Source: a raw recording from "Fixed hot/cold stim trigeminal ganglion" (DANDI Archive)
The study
Larval zebrafish are imaged while flowing water is warmed and cooled in a fixed sequence, to ask how neurons of the trigeminal ganglion (somatosensory neurons of the head) respond; the description also names the lateral hypothalamus.

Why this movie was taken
It is one of many, with several planes per fish, each with its own run. Here: fish 60, 5 days post fertilisation, nac -/-; Elavl3-H2B:GCaMP6s, plane index 2, aimed at the trigeminal ganglion; neighbouring brain and ganglia may be in view. Neuronal nuclei brighten as calcium rises. The file name's 'vglut' may mean a second label. Single grey panel, 0.434 µm per pixel, 198 frames, 0 to 1073 s, 13 raw frames (5.4 s) averaged per frame, so fast events are blurred. Fixed contrast, no motion or bleaching correction; sideways or depth shifts can mimic activity. Orientation may be rotated or mirrored. Water (°C): 24.6 at 0 s, 20.0 at 85 s, 24.6 at 123 s, 29.4 at 179 s, 28.4 at 201 s, 32.4 at 233 s, 31.0 at 325 s, 19.6 at 421 s, 18.7 at 503 s, 24.5 at 553 s, 25.3 at 632 s, 30.9 at 670 s, 31.1 at 740 s, 25.4 at 821 s, 24.3 at 875 s, 19.4 at 930 s, 18.7 at 975 s, 27.6 at 1030 s, 25.6 at 1057 s, 28.6 at 1073 s.

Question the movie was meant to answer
Does nuclear fluorescence change with water temperature, in which cells, and when?

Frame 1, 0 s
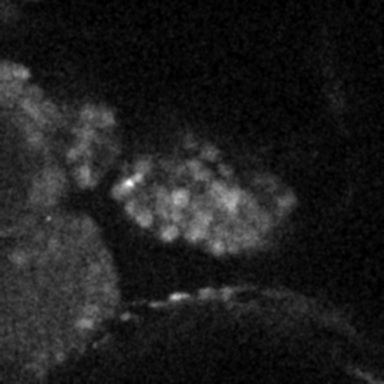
The oval cluster of neurons between the brain and the curved edge of what is probably the eye is most likely the trigeminal ganglion. Its cell bodies send one branch to the skin of the head and another into the hindbrain. A smaller cluster lies between it and the brain, and could be a neighbouring cranial ganglion or a separate lobe of the same one. In other work, thermosensory neurons use temperature-gated channels, including TRPA1 and TRPV1 family members, to turn warming or cooling into depolarisation; calcium then enters and spreads to the nucleus, where H2B-GCaMP6s reports it with a lag of seconds. The temperature cycles will test whether separate cells follow heat, cold or the change itself.

At 24.6 °C, before the first cooling, the ganglion neurons already differ in nuclear signal: several rounded nuclei stand out among dimmer neighbours. That could reflect resting calcium or simply unequal reporter expression, which one frame cannot separate. The brightest structure, at the ganglion's brain-facing end, is elongated, so it may be an active neuron, overlapping cells or a non-neuronal source. The bright flecks along the eye margin are probably autofluorescent pigment cells. The brain's packed nuclei are dimmer and more even, with no obvious widespread activation.

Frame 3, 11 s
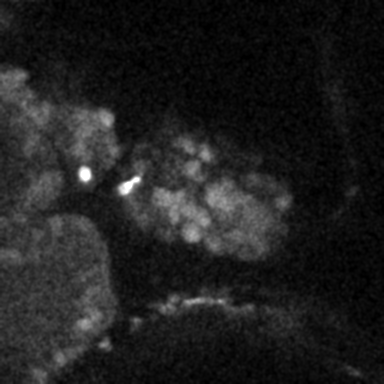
The imaged plane is passing into slightly different tissue, so most of the apparent change in the trigeminal ganglion is probably anatomical rather than calcium. Nuclei along the ganglion's brain-facing lower border fade while others become clearer deeper inside it, and the brain edge and the eye-margin flecks change shape as well. Calcium activity would not redraw all of these together.

One nucleus in the smaller cluster is the best candidate for real activity. It was only modestly bright at 0 and 5 s, then became intensely bright by 11 s while its neighbours stayed dim. A burst of firing could do this through calcium entry that reaches the nucleus, but a bright object coming into focus could look the same. The elongated source at the ganglion's end had already brightened by 5 s and now looks two-lobed, perhaps two adjoining bodies. Neither change can yet be tied to cooling; a decay over the following seconds with the plane steady would favour calcium.

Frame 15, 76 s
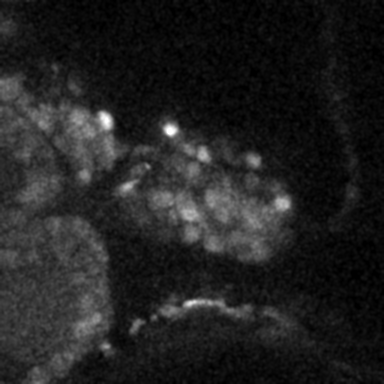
A few separate neurons are probably raising their calcium as the water cools toward 20 °C, while most of the trigeminal ganglion stays near its earlier level. From about 22 s the tissue outlines hold steady, so single-nucleus changes are now more credible. One nucleus on the ganglion's outer margin, on the side away from the eye, is barely visible through 54 s, bright at 65 s and brighter at 76 s. A nucleus at the end farthest from the brain climbs more gradually from about 54 s, with a smaller rise in a nearby marginal cell. In the smaller cluster, an edge nucleus brightens only by 76 s.

Such staggered onsets could reflect different cold thresholds, perhaps through TRPA1-family or other cold-sensitive channels; the mammalian cold receptor TRPM8 is not a candidate, since its gene is missing from the zebrafish genome (PMC4614861). Spontaneous or flow-evoked firing is also possible; later coolings will test this.

The early bright nucleus and elongated source both dimmed by 22 s, but the plane was still settling, so that fall does not prove calcium decay. The nucleus then flares again at 27 to 33 s and, more strongly, at 60 s before fading by 76 s. With the plane now steady, these flares are probably bursts of firing, and they do not follow the cooling.

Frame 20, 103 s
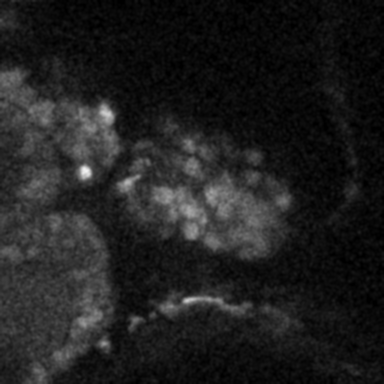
The cooling-linked neurons are losing their calcium signal as the water passes its coldest point near 85 s and starts to rewarm. The ganglion's outer marginal nucleus stays bright through 82 s, fades from 87 s and is almost lost among its surroundings by 103 s. The nucleus at the far end and its marginal neighbour fall over the same period. Because the decline begins near the trough, while the water is still cool, these cells probably signal falling temperature or adapt quickly, rather than tracking steady cold. Most ganglion nuclei hold their level, so the small tissue shift is unlikely to explain it all.

The smaller cluster's edge nucleus runs later, peaking around 87 to 93 s before dropping, perhaps with a colder threshold or slower calcium clearance. A lower nucleus there, probably the one that brightened at 11 s, jumps between 93 and 98 s and has begun to dim by 103 s. This makes a calcium burst at 11 s more plausible; it could now be a rewarming response or spontaneous firing.

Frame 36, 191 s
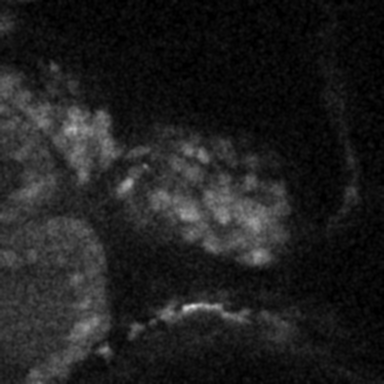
One neuron of the smaller cluster is probably starting to respond to warmth, but the trigeminal ganglion as a whole does not switch on as the water climbs from about 24 °C to a peak near 29 °C. This nucleus, just beside the lower one, brightens at 153 to 158 s soon after warming begins, dips, becomes intense at 174 s and is lost by 191 s. Two bursts on one warming fit a response to rising temperature, or unstable firing near threshold.

Within the ganglion the changes are small. A nucleus on the eye-facing margin, toward the end farthest from the brain, becomes distinct by 174 s and slightly brighter by 185 to 191 s; an isolated nucleus deeper in that half rises modestly at 174 s. Heat-gated TRPV1 could drive both, but the next warming must confirm them. Near the outer margin, another nucleus peaks around 142 s and then fades while warming continues, so it does not track absolute heat. The elongated source at the brain-facing end brightens abruptly at 131 s and fades after 158 s.

The lower nucleus flickers throughout, suggesting spontaneous firing. The edge nucleus only flickers at 147 s, far below its cold response, and then sinks to its lowest level near the heat peak, which fits its cold link.

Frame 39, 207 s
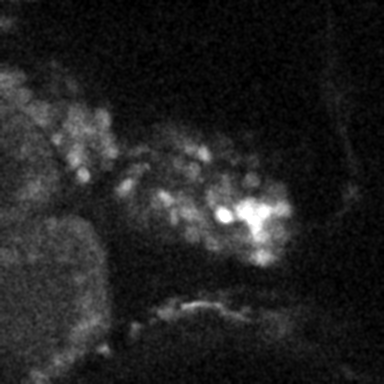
A group of neurons in the half of the trigeminal ganglion farthest from the brain has just switched on together, the strongest response so far. Through 202 s these cells barely differ from their neighbours; by 207 s one isolated nucleus and an adjoining cluster are intensely bright, consistent with near-simultaneous firing and calcium reaching their nuclei. The eye-facing marginal nucleus, which had dimmed at 196 to 202 s, jumps with them, and a nucleus in the brain-facing half brightens modestly. The tissue does not move between these frames and the brain stays quiet, so refocusing is not a good explanation.

The water has begun rewarming and is near 29.4 °C. The isolated nucleus rose only weakly at the earlier 29.4 °C peak, so a fixed heat threshold alone fits poorly; renewed warming, sensitisation, or touch or movement of the fish could each recruit the group.

The eye-facing nucleus therefore belongs with this shared event more than with a steady warmth response. The smaller cluster's lower nucleus and one on the ganglion's outer margin had already begun rising by 196 s, so they probably answer to a different drive.

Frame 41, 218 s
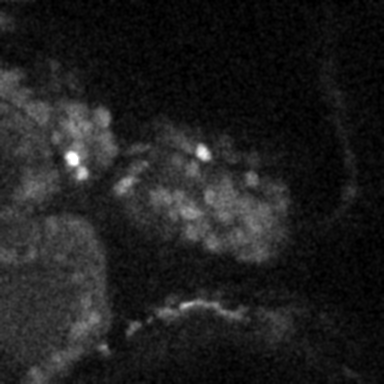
The grouped response in the half of the trigeminal ganglion farthest from the brain has collapsed: its intensely bright nuclei lose most of their signal by 212 s and have blended in by 218 s, although the water is still warming toward 32.4 °C. These cells therefore do not simply report sustained heat. A brief, shared volley, perhaps from touch-sensitive neurons excited by a movement of the fish, fits better. The tissue does slip by roughly 0.6 µm at 212 s, but that is small beside a nucleus, and the rise came with no slip at all, so calcium clearing after a short burst explains the fall better than cells leaving the plane.

Other neurons follow a slower course. The ganglion's outer marginal nucleus intensifies by 212 s and stays bright at 218 s. In the smaller cluster, the nucleus beside the lower one climbs through 212 to 218 s, as the lower one brightens slightly. Calcium is probably accumulating during repeated firing, but the neighbour also burst and faded during the previous warming, so persistence toward the heat peak matters.

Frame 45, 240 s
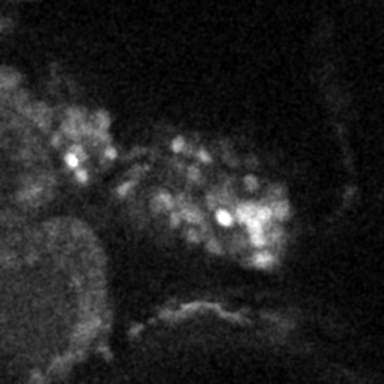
The neurons in the half of the trigeminal ganglion farthest from the brain are firing in repeated shared volleys near the heat peak. The isolated nucleus and adjoining cluster brighten at 223 s, weaken by 229 s, blend in at 234 s and return even brighter at 240 s. A nucleus on the smaller cluster's ganglion-facing margin brightens at 223 and 240 s too, so the volley probably recruits cells beyond the distal group. The head also jumps by about 0.7 µm into each of these two frames, roughly three times the usual step. Movement of the heated fish could excite touch neurons; equally, a heat-driven volley could have made the fish struggle.

The outer marginal nucleus does the opposite, dimming at 223 and 240 s and recovering by 234 s; the tissue jump may carry it partly out of the plane. A nucleus beside it stands out only at 240 s and may be newly recruited.

In the smaller cluster, the nucleus beside the lower one stays bright through every volley and through the 32.4 °C peak near 233 s, strengthening its claim as a warmth-responsive cell.

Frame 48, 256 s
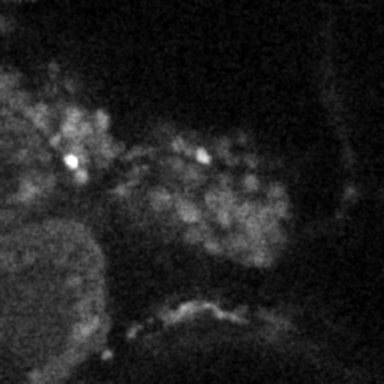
The trigeminal neurons farthest from the brain are cycling between bright and dim while the water stays hot, near 32 °C. The isolated nucleus and its adjoining cluster are down at 245 s, up again but weaker at 251 s, and down at 256 s. At 251 s the tissue hardly moves and the outer marginal nucleus keeps its full brightness, so this rise is a calcium volley rather than refocusing, and a visible jerk of the head is not needed for every volley. Falls of this size within about 5 s recur without a matching shift, so they probably show calcium clearing after short bursts. Heat-sensitised firing, or touch too slight to displace the head, could drive them.

Other neurons hold their signal. The outer marginal nucleus strengthens through 245 to 251 s and remains bright at 256 s, and the smaller cluster's brightest nucleus persists throughout, consistent with sustained warmth-driven firing. The cell beside the outer marginal one stays bright at 245 s but fades by 251 s, a burst of about 10 s.

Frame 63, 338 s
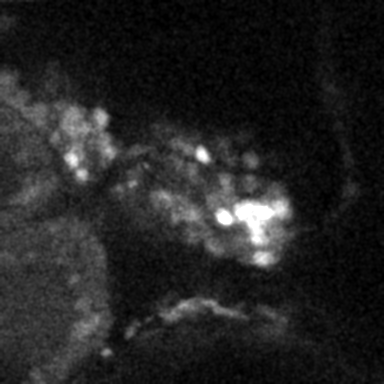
The trigeminal neurons farthest from the brain fire together again at 338 s, near 30 °C, just as the hot plateau gives way to cooling. Between the two, they fired one more full volley at 261 s, as strong as that at 240 s, then only weaker, smeared rises from 294 to 310 s, and were low at 327 s. Steady heat near 31 to 32 °C therefore does not keep them strongly active. The head shifts by about half a micrometre into both the 261 and 338 s frames, roughly twice the usual step: too little to bring a whole group into view, but consistent with the fish moving. The group has now fired on rewarming, in steady heat and on cooling, so thermal direction does not explain it; touch during movement or a flow change could recruit mechanosensory or polymodal cells.

A nucleus at the ganglion's far edge has risen by 283 s and stays raised, suggesting a separate, slower drive. The cell beside the outer marginal nucleus bursts again at 261 to 272 s.

The outer marginal nucleus is dim from 261 to 300 s before recovering by 321 s, so my sustained-firing reading was too strong. The smaller cluster's brightest nucleus holds through 321 s and dips only briefly around 332 s, still consistent with warmth-driven activity.

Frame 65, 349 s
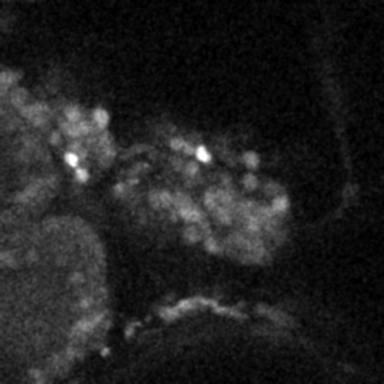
The synchronous burst in the trigeminal neurons farthest from the brain is over, and calcium is probably clearing from their nuclei as the water cools. The isolated nucleus and adjoining cluster lose most of their signal by 343 s, with a weak remainder, and blend in by 349 s. The tissue slips back by about half a micrometre at 343 s, but that is a small fraction of a nucleus, so calcium decay explains the loss better than refocusing; the slip itself suggests the fish moved around the volley. Cooling itself is not keeping these cells active, so a brief trigger such as movement, touch or a flow change still fits. The far-edge nucleus fades less and stays distinct, supporting its separate drive.

The outer marginal nucleus remains intense, and the cell beside it flares modestly at 343 to 349 s. In the smaller cluster, the brightest nucleus recovers by 343 s and its lower neighbour brightens by 349 s. The water is still near 29 °C, so the brightest nucleus's recovery is compatible with a warmth response, though spontaneous firing or a response to temperature change could also explain it.

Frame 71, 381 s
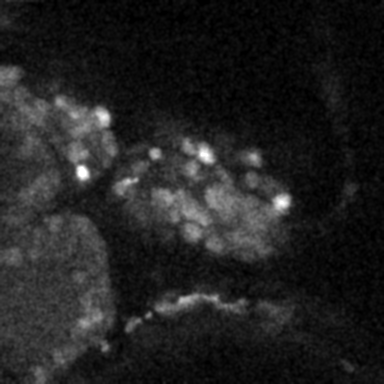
Cooling is probably shifting activity from warmth-linked neurons to others that respond as the temperature falls. At the end of the trigeminal ganglion farthest from the brain, the far-edge nucleus brightens progressively from 354 s to 381 s, and the marginal cell near it is also raised from about 354 s. Both climbed during the first cooling, so cold-gated channels or sensitivity to falling temperature could drive them, though the far-edge cell's earlier rise during heat argues against a pure cold sensor. The synchronous group stays quiet, so steady cooling does not trigger it.

In the smaller cluster, the warmth-linked nucleus fades toward its neighbours' level by 376 to 381 s, so its recovery at 343 s was brief. Its lower neighbour strengthens and stays bright. The edge nucleus surges from 359 s, peaks around 365 to 370 s and slips only partly by 381 s, staying well above its warm level, so its cold-linked drive repeats. The outer marginal nucleus hardly dims.

A small nucleus at the ganglion's brain-facing end flares at 354 to 359 s, disappears by 370 to 376 s and brightens again at 381 s; repeated bursts are likely, because neighbouring nuclei keep their shape.

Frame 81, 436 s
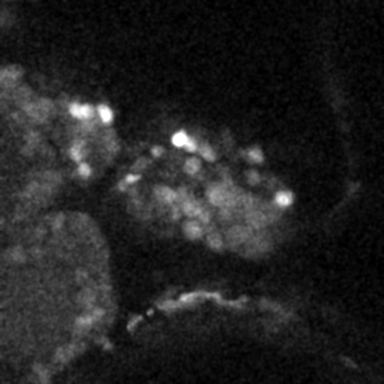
Cooling is recruiting separate neurons in sequence, and calcium stays raised in some of them as the water levels off in the cold. In the smaller cluster, nuclei beside the edge nucleus begin brightening by 398 s and become intense by 409 s, when the water is probably near 21 °C, then hold through 436 s. The edge nucleus stays bright and strengthens from 419 s, consistent with a cold-driven component.

On the trigeminal ganglion's outer margin, a nucleus emerges at 425 s and is intense at 436 s, just after the water reaches about 19.6 °C. It is not the first cooling's responder, which lay about 7 µm farther out along the margin and stays dark here. Instead it matches the cell beside the outer marginal nucleus that burst in the heat at 240 and 272 s, so cold alone cannot be its drive. Cold-gated channels with different thresholds could explain the staggered onsets in the smaller cluster.

The previously bright outer marginal nucleus fades gradually, and the smaller cluster's lower nucleus drops after 419 s, suggesting less firing in cells active earlier. The elongated source at the brain-facing end brightened by about 398 s and stays raised. The far-edge nucleus stays bright, while the synchronous group remains quiet.

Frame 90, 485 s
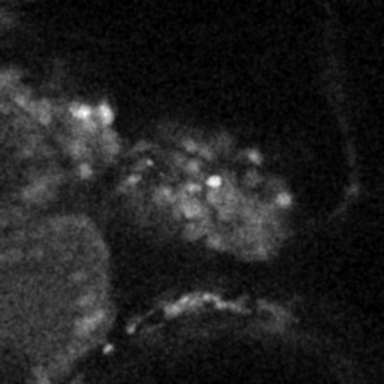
In the sustained cold, cells recruited near the end of the cooling show partial adaptation, with occasional bursts in other trigeminal neurons. The ganglion's outer-margin nucleus stays intense at 447 s, drops sharply by 452 s and blends in by 463 s. Its loss begins while the tissue is steady and the water is about 19 °C, so it does not report steady cold; because it also burst for 10 to 15 s in the heat, it may be an intermittently bursting cell rather than a cooling sensor.

The cold-recruited nuclei in the smaller cluster and the far-edge nucleus weaken gradually but stay raised, which fits slow adaptation, for example desensitisation of cold-gated channels.

A nucleus in the brain-facing half flares at 463 to 468 s and is gone by 479 s. Another, mid-ganglion, becomes intense by 474 s, peaks at 479 s and remains bright at 485 s. A delayed cold response or spontaneous firing could explain them. The synchronous group stays quiet.

The smaller cluster's lower nucleus flares at 441 s, dims by 458 s, recovers at 463 to 479 s and dims again, so its firing is intermittent rather than steadily declining.

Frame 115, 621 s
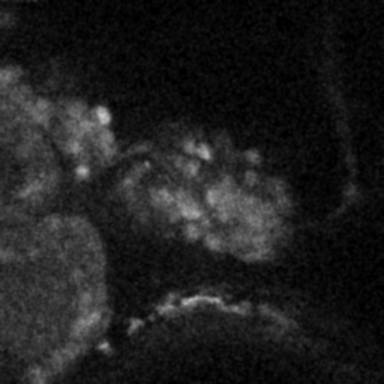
Rewarming is switching off most of the cold-linked neurons. At 507 s, near the 18.7 °C trough, the far-edge nucleus and the bright neighbours of the smaller cluster's edge nucleus are already weakening. By 528 s, with the water probably near 22 °C, they have blended in, and the edge nucleus has faded too. Closing of cold-gated channels, added to earlier adaptation, could explain this. The far-edge cell's loss strengthens its cold link. The mid-ganglion flare is gone by 507 s, so it was a burst rather than lasting cold activity.

The smaller cluster's lower nucleus does the opposite: nearly invisible through 517 s, it is suddenly bright at 523 s, soon after rewarming begins, then keeps flaring and dimming every 10 to 20 s through 621 s at almost steady temperature. It also jumped after the first trough, supporting a rewarming trigger, although its continued flicker points to spontaneous firing as well.

The edge nucleus recovers slightly from 572 to 621 s near 25 °C, so cold cannot be its only drive. Two outer-margin nuclei burst briefly, one at 605 to 610 s and its neighbour at 621 s, possibly spontaneously. No synchronous volley occurs during this rewarming to 25 °C.

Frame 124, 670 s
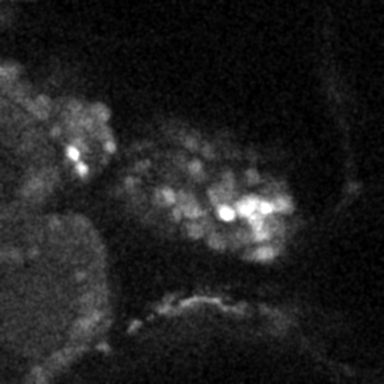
Heating recruits two sets of neurons in turn: first the warmth-linked cell of the smaller cluster, then the synchronous trigeminal group farthest from the brain. The smaller cluster's nucleus beside the lower one begins rising at 648 s, near 27 to 28 °C, and is intense at 664 s and 670 s. Its repeat at a second warming makes a thermal drive more credible. The lower nucleus is bright with it, but it was already bright at 632 s.

The synchronous group is near its surroundings' level at 664 s, then surges by 670 s at about 30.9 °C, with the nucleus on the eye-facing margin and the one on the smaller cluster's ganglion-facing margin joining in. The head jumps by nearly 0.9 µm into this frame, one of the largest steps in the recording. All the group's strong volleys so far came in water above about 29 °C, so heat-gated channels may drive or sensitise these cells; but heat could instead make the fish struggle, with touch or movement as the immediate trigger.

The edge nucleus fades from about 626 s as warming begins, while the outer-part flare at 621 to 626 s was brief.

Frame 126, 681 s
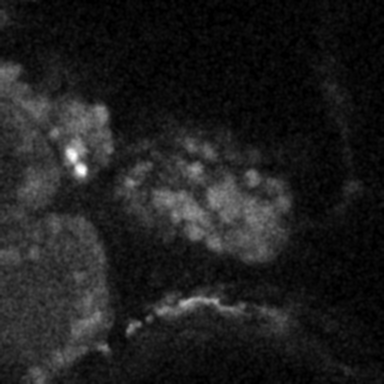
The trigeminal neurons farthest from the brain have stopped their shared burst even though the water is still hot, probably near 31 °C. The isolated nucleus, the adjoining cluster and the eye-facing marginal nucleus lose most of their signal by 675 s, and the faint remnants blend in by 681 s. Steady heat alone therefore does not hold these cells active: they may respond to the warming step and adapt, or heat may sensitise them to a brief touch or movement.

The nucleus on the smaller cluster's ganglion-facing margin rises and falls with them, bright at 670 s and lost at 675 s, as it did at 223 and 240 s, so it is probably a partner in the volley. The head also shifts noticeably at both 670 and 675 s. A struggle by the heated fish could both move the tissue and excite touch neurons, and the shift may sharpen the apparent fall slightly.

The smaller cluster's warmth-linked nucleus does not dim and its lower neighbour stays bright, so their firing outlasts the burst.

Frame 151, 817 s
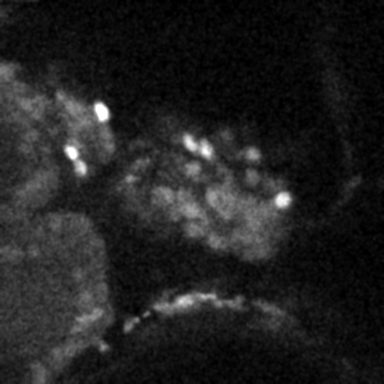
In the second heat, the trigeminal group farthest from the brain keeps firing shared volleys, and falling temperature then drives separate neurons well before the water becomes cold. The group fires strongly at 697 s, again at 714 s, more weakly at 735 s, strongly at 746 s, and for the last time at 779 s, after cooling has begun but with the water still near 29 °C. Each volley is short, mostly gone within 5 to 10 s. A volley early in cooling also came at 338 s. The head moves more than usual into several of these frames, which again fits touch or struggle. The nucleus on the smaller cluster's ganglion-facing margin joins some volleys but also fires alone at 795 to 801 s.

The far-edge nucleus is hidden at 724 s, distinct by 752 s, soon after 31.1 °C, and climbs steadily to intense at 817 s, near 25 °C. Repeating its rise across a second hot-to-cool transition suggests sensitivity to cooling itself, so I tied this cell too closely to cold at 621 s. Two adjoining outer-margin nuclei follow a similar course, strengthening most between 773 and 795 s. Another outer-margin nucleus stands out only at 817 s, perhaps with a lower threshold.

The edge nucleus rises from about 714 s during the heat, then climbs further through cooling, so cooling probably adds to another drive. The warmth-linked nucleus stays mostly intense despite cooling, weakening a simple heat code, while its lower neighbour flickers.

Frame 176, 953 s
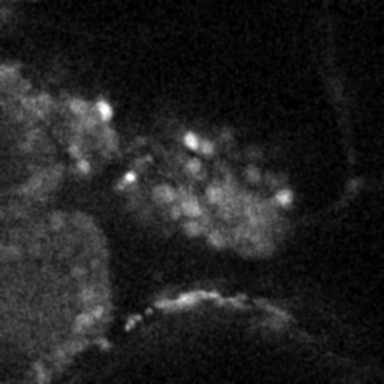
Cooling is probably recruiting a small neuron at the trigeminal ganglion's brain-facing end. It is only modestly raised through the plateau near 24.5 °C, becomes intense at 904 to 910 s as the water falls below about 22 °C, and stays bright at 931 and 953 s, near 19 °C. The same spot also brightened during the previous cooling, around 387 to 440 s, so a cold-linked drive is plausible; the nucleus that flared at 354 s is a different cell, about 16 µm away.

The far-edge nucleus fades from about 839 to 882 s once temperature levels off, supporting sensitivity to cooling, and regains about half of its rise by 937 to 953 s. The edge nucleus fades by 861 s but is fully bright again by 904 s and stays so, while its neighbours brighten only weakly. One of the two adjoining outer-margin nuclei becomes intense from 904 s, and the marginal cell near the far end bursts at 882 and 926 s. The neuron that led the first cooling flares only weakly, at 915 to 926 s. A smaller temperature step, or adaptation from the previous cooling, could explain the muted responses.

The smaller cluster's "warmth-linked" nucleus is lost by 861 s, then bursts at 888 s near 23 °C and at 920 s near 20 °C, so that label was too strong. Its lower neighbour flickers independently. The synchronous group stays quiet.

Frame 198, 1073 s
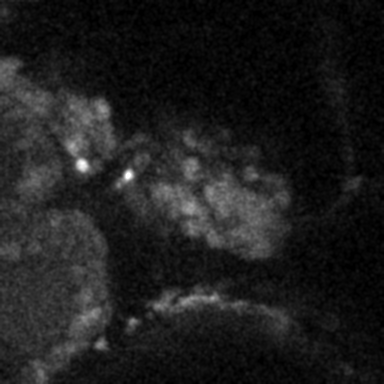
Rewarming from the last cold trough reverses the balance between cooling-linked neurons and the smaller cluster's lower cell. The edge nucleus is intense through 980 s, just after the 18.7 °C trough, fades by 991 s and is near its neighbours' level by 1013 s. The far-edge nucleus peaks around 975 s, flickers back at 1013 s and is lost by 1024 s, near 27.5 °C. Closing of cold-gated channels could explain both losses, although the eye margin also changes shape from 1013 s, so a depth shift may contribute.

The lower nucleus, faint at 970 to 975 s, jumps to full brightness at 980 s, almost at the moment the water turns, and then flickers at a high level to 1073 s. It has now brightened within about 20 s of all three cold troughs, the best evidence for a rewarming response, though it also fires at other times.

The small brain-facing nucleus stays intense throughout, weakening my cold-linked reading. The outer-margin nucleus dims, partly recovers by 1040 s, then fades, so it follows no simple temperature code. No synchronous volley is seen by 28.6 °C; since the strong volleys all came in water above about 29 °C, this does not test whether further heating would trigger one.

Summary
Trigeminal neurons sense the skin of the head and pass signals to the hindbrain. Elsewhere, temperature-gated channels are known to depolarise such cells; here H2B-GCaMP6s reports the resulting nuclear calcium seconds later. Most ganglion nuclei changed little, while a few responded at different times. An outer-margin neuron rose with the first cooling (65 to 82 s) and returned only weakly at 915 to 926 s; a different cell about 7 µm away burst both in heat (240, 272 s) and in cold (425 to 452 s). The far-edge neuron rose during coolings (65 to 82 s, 354 to 447 s, 752 to 833 s, about 975 s) and was lost on rewarming by 528 s and 1024 s. A group farthest from the brain fired short shared volleys at 207, 223, 240, 251, 261, 338, 670, 697, 714, 735, 746 and 779 s, always above about 29 °C. In the smaller cluster beside the brain, possibly another ganglion, the edge nucleus rose with every cooling, one nucleus stayed bright through both hot plateaus (about 218 to 354 s and 664 to 817 s, with brief dips), and a lower nucleus brightened after all three cold troughs (98, 523 and 980 s).

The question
Partly answered. Nuclear fluorescence changes in a small subset of cells, some repeatedly linked to temperature. For cooling, the best evidence is the far-edge neuron within the ganglion, although it also rose during heat at 283 s, and the smaller cluster's edge nucleus (87, 365, 817 and 904 to 975 s). For warmth, it is the smaller cluster's plateau-bright nucleus, although it also burst at 888 and 920 s in cooler water. The lower nucleus gives the best rewarming evidence but fires at other times too. The distal volleys are heat-associated here, yet they do not track temperature, and another recording of the same fish shows what is probably the same group firing at about 20 to 27 °C. Depth shifts, few cycles, fixed stimulus order and possible flow or touch prevent firm assignments.

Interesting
1. The distal group fires together and fades within about 5 to 10 s. The head moves about 0.45 µm on average into volley frames, against 0.26 µm overall, so touch or struggle may be the trigger, with heat making struggles or responses more likely. Confidence is high that most volleys are calcium, since those at 207 and 251 s came without a shift and nearby nuclei held their level, moderate for the link to movement and low on cause. Tail tracking, a calcium-insensitive nuclear label and touch at different temperatures would test this.

2. The far-edge neuron brightens from about 31 to 25 °C, well above the cold range, then fades at the plateau by 882 s. It may encode falling temperature rather than cold itself. Confidence is moderate to low. Cooling ramps of different speeds and starting temperatures would separate these; TRPA1 mutants could test one channel, but TRPM8 is absent from zebrafish (PMC4614861).

3. The smaller cluster's lower nucleus brightens within about 20 s of every trough, which could be release from cold-evoked inhibition, or a warming-sensitive cell in a neighbouring ganglion. Confidence is moderate to low for the repeat, because the cell flickers throughout, and low for the mechanism. Randomised temperature steps, anatomical markers and synaptic blockade would help.

